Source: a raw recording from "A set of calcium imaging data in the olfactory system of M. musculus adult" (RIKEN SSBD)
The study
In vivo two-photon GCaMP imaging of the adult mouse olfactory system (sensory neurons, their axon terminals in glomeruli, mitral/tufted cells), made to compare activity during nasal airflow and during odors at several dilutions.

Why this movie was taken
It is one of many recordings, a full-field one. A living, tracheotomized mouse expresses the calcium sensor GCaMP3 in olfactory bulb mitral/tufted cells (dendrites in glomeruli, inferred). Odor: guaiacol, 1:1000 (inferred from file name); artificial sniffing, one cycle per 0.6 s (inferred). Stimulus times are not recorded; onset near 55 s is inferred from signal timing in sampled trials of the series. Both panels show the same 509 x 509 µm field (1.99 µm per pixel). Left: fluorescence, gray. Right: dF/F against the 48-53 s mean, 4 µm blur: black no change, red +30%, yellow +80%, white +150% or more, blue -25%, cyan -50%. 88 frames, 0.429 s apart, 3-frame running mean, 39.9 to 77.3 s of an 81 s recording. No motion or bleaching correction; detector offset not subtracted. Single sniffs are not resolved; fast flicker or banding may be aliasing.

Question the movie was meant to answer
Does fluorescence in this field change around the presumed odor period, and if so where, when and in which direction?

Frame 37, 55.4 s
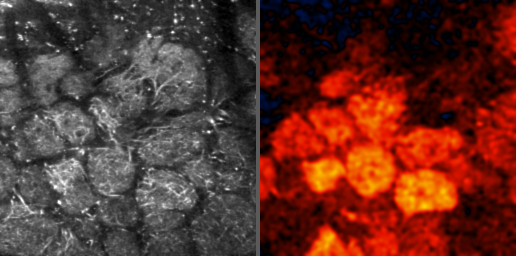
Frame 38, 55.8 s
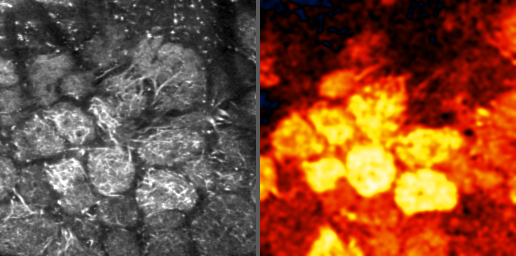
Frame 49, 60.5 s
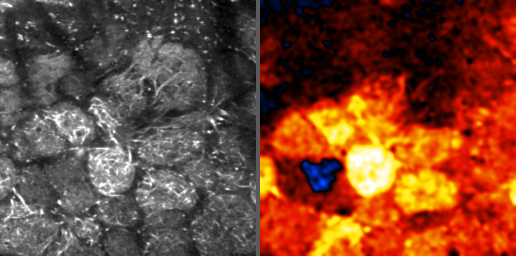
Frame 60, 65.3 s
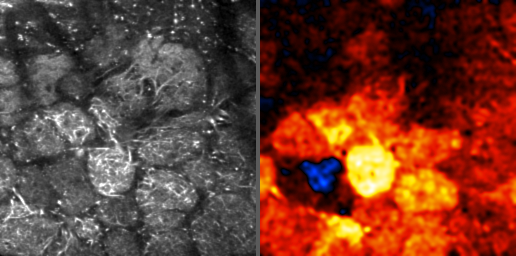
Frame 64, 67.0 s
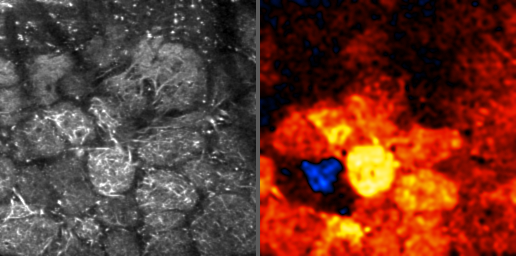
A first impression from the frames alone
One of the first glomeruli to respond collapses within about 2 s and stays below baseline through and after the odor. Seen: this area rises among the first at 54.9 to 55.4 s and exceeds +120%. It falls to baseline by 58.8 s, then sits sharply bounded at roughly 10 to 20% below it to 77.3 s, while touching neighbours stay high. Its earlier 1.5 s airflow beat fades, and the loss of odor excitation at 67.8 s does not release it. Inference: beyond lateral inhibition, its receptor neurons, if they are the most guaiacol-sensitive, could enter depolarization block. That would remove both odor and airflow drive and could outlast the odor. An early lead followed by dropout is what this model predicts.

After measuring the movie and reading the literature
Odor-excited glomerulus falls silent and stays silent
In one mouse smelling guaiacol, a single odor-processing unit brightens strongly for about two seconds, then drops below its resting level, loses a rhythm that probably follows nasal airflow, and stays low for at least nine seconds after the odor signal falls, in all three trials examined; the cause is not known.

The cause of this silence is untested: no sensory-terminal calcium, glutamate, dilution series or drug movie was available, and one prediction of the first reader's model, an early lead, fails in 2 of 3 trials.

What is seen is firm. Guaiacol excites many glomeruli here, and one then does the opposite of its neighbours. The tufts in the upper part of the mottled patch reach +147%, lose half of that in 1.3 s, cross baseline near 58.8 s, and sit at -18 to -23% during the odor and -29% afterwards, without recovery by 77.3 s. This holds in 3 of 3 trials for 1 glomerulus in 1 field. No block outside it dips below -5% in all trials. Resting fluorescence is similar in the three trials, so the glomerulus appears to recover between them.

Processing is unlikely to have made it. Averaging cannot produce a value lower than all the raw ones; drift is at most 0.35 px, and neuropil correction deepens the dip. The running mean does make the onset order unreliable.

Before odor the target beats with a 1.5 s period, as a 0.6 s sniff would appear at this frame rate; the identity is inferred. The beat falls from 3.6% to the off-frequency level while two other glomeruli keep a rhythm. That fits a loss of airflow drive, but the link is loose. Four of 8 beating blocks outside the target also lose most of their beat after odor, 1 of them during odor too, and none dips. The lower part of the same patch is among them. The agreement between beat size and dip size that I first leaned on is not a test, because the smoothing correction can put the beat anywhere from 12 to 36%.

Two explanations are about equal. Falling sensory input, by desensitization or block, fits glutamate dropping below baseline and peripheral habituation (PMC8059884; PMC4585128). Inhibition in the bulb fits too: M/T suppression requires circuit glutamate transmission (PMC8578712), and some neighbours remain raised after the odor. Depolarization block alone is about 15%.

The nearest opened paper, PMC8059884, already has excited-then-suppressed glomeruli. What remains is a dip that outlasts the odor and a resting rhythm lost with it, in one glomerulus. The source paper could not be read and may show this. Imaging sensory terminals of this glomerulus across dilutions would decide.

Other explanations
1. Inhibition in the bulb (within or between glomeruli, or on external tufted cells): about 40%, not separable here. For: M/T suppression persists under GABA-B block and is eliminated by glutamate-receptor block (PMC8578712); smaller responses of sensitive M/T glomeruli at high dose are explained by inhibition (PMC11908152). Neighbours round, R-lower and bottomL remain +35 to +60% at 70-77 s, so inhibition could persist. Against: the dip does not release when neighbours fall at 67.8 s, a weak objection for the same reason.
2. Afterhyperpolarization or another intrinsic change in M/T cells: about 15%. Untested; nearly 20 s is long.
3. Artefact: below 5%. Drift, bleaching and neuropil measured and rejected. A 3-frame mean or blur cannot create a value below all the raw values; the running mean can shift onset by about a frame, so the early lead is not reliable. Detector offset and display scaling change percentages, not the sign. Focus shift and blood absorption were not measured directly; a single sharply bounded glomerulus, repeated in 3 trials, makes them unlikely.
The further fall at 67.8 s (-22 to -28%) may be loss of scattered light from neighbours.

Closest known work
Nearest opened: PMC8059884 (passages). Mouse glomerular glutamate and M/T calcium: adaptation at higher dose, 3.5% biphasic excited-and-suppressed pairs, M/T suppression with glutamate below baseline. Same: excitation and suppression in one glomerulus. Differs: 3-4 s odors, other odors. Left as new: a dip lasting past odor offset together with a lost pre-odor rhythm; not seen in the passages read.
PMC8578712 (opened): M/T suppression survives GABA-B block and is abolished by glutamate blockers; favours circuit inhibition.
PMC11908152 (opened): nearly half of M/T glomeruli give smaller responses at high dose, attributed to inhibition; the authors say this is not rapid adaptation.
PMC8474650 (opened): 18/500 output measurements change from excitation to suppression over repeated pulses; a complex dynamic not seen in input.
PMC4585128 (opened): minutes-long M/T habituation of peripheral origin.
PMC6666444 (Lecoq 2009; tried, not in the open collection; known through citations): fast peripheral adaptation at high concentration, possibly the closest idea.

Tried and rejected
Early-lead claim: 1 of 3 trials.
Dropout as unique: a small glomerulus at row 82, column 77 also falls, from +109% to +11%, and ends at +1% with no dip.
Beat loss as unique: among 12 blocks that beat in 3/3 trials, 4 of 4 in the target and 1 of 8 outside lose over 60% during and after odor; 4 of 8 outside lose it after odor. The outside blocks can belong to the same glomerulus, so they are not independent.
Free frequency fits often hit the 1.16 Hz edge, including the trial 4 pre-odor window and the trial 5 dip window; replaced by a fixed 0.66 Hz fit with off-frequency controls.
Match of beat size to dip size: withdrawn as evidence, gain too uncertain.
Drift, bleaching, neuropil: rejected.
Another trial, Guaiacol_1, was not in the list.

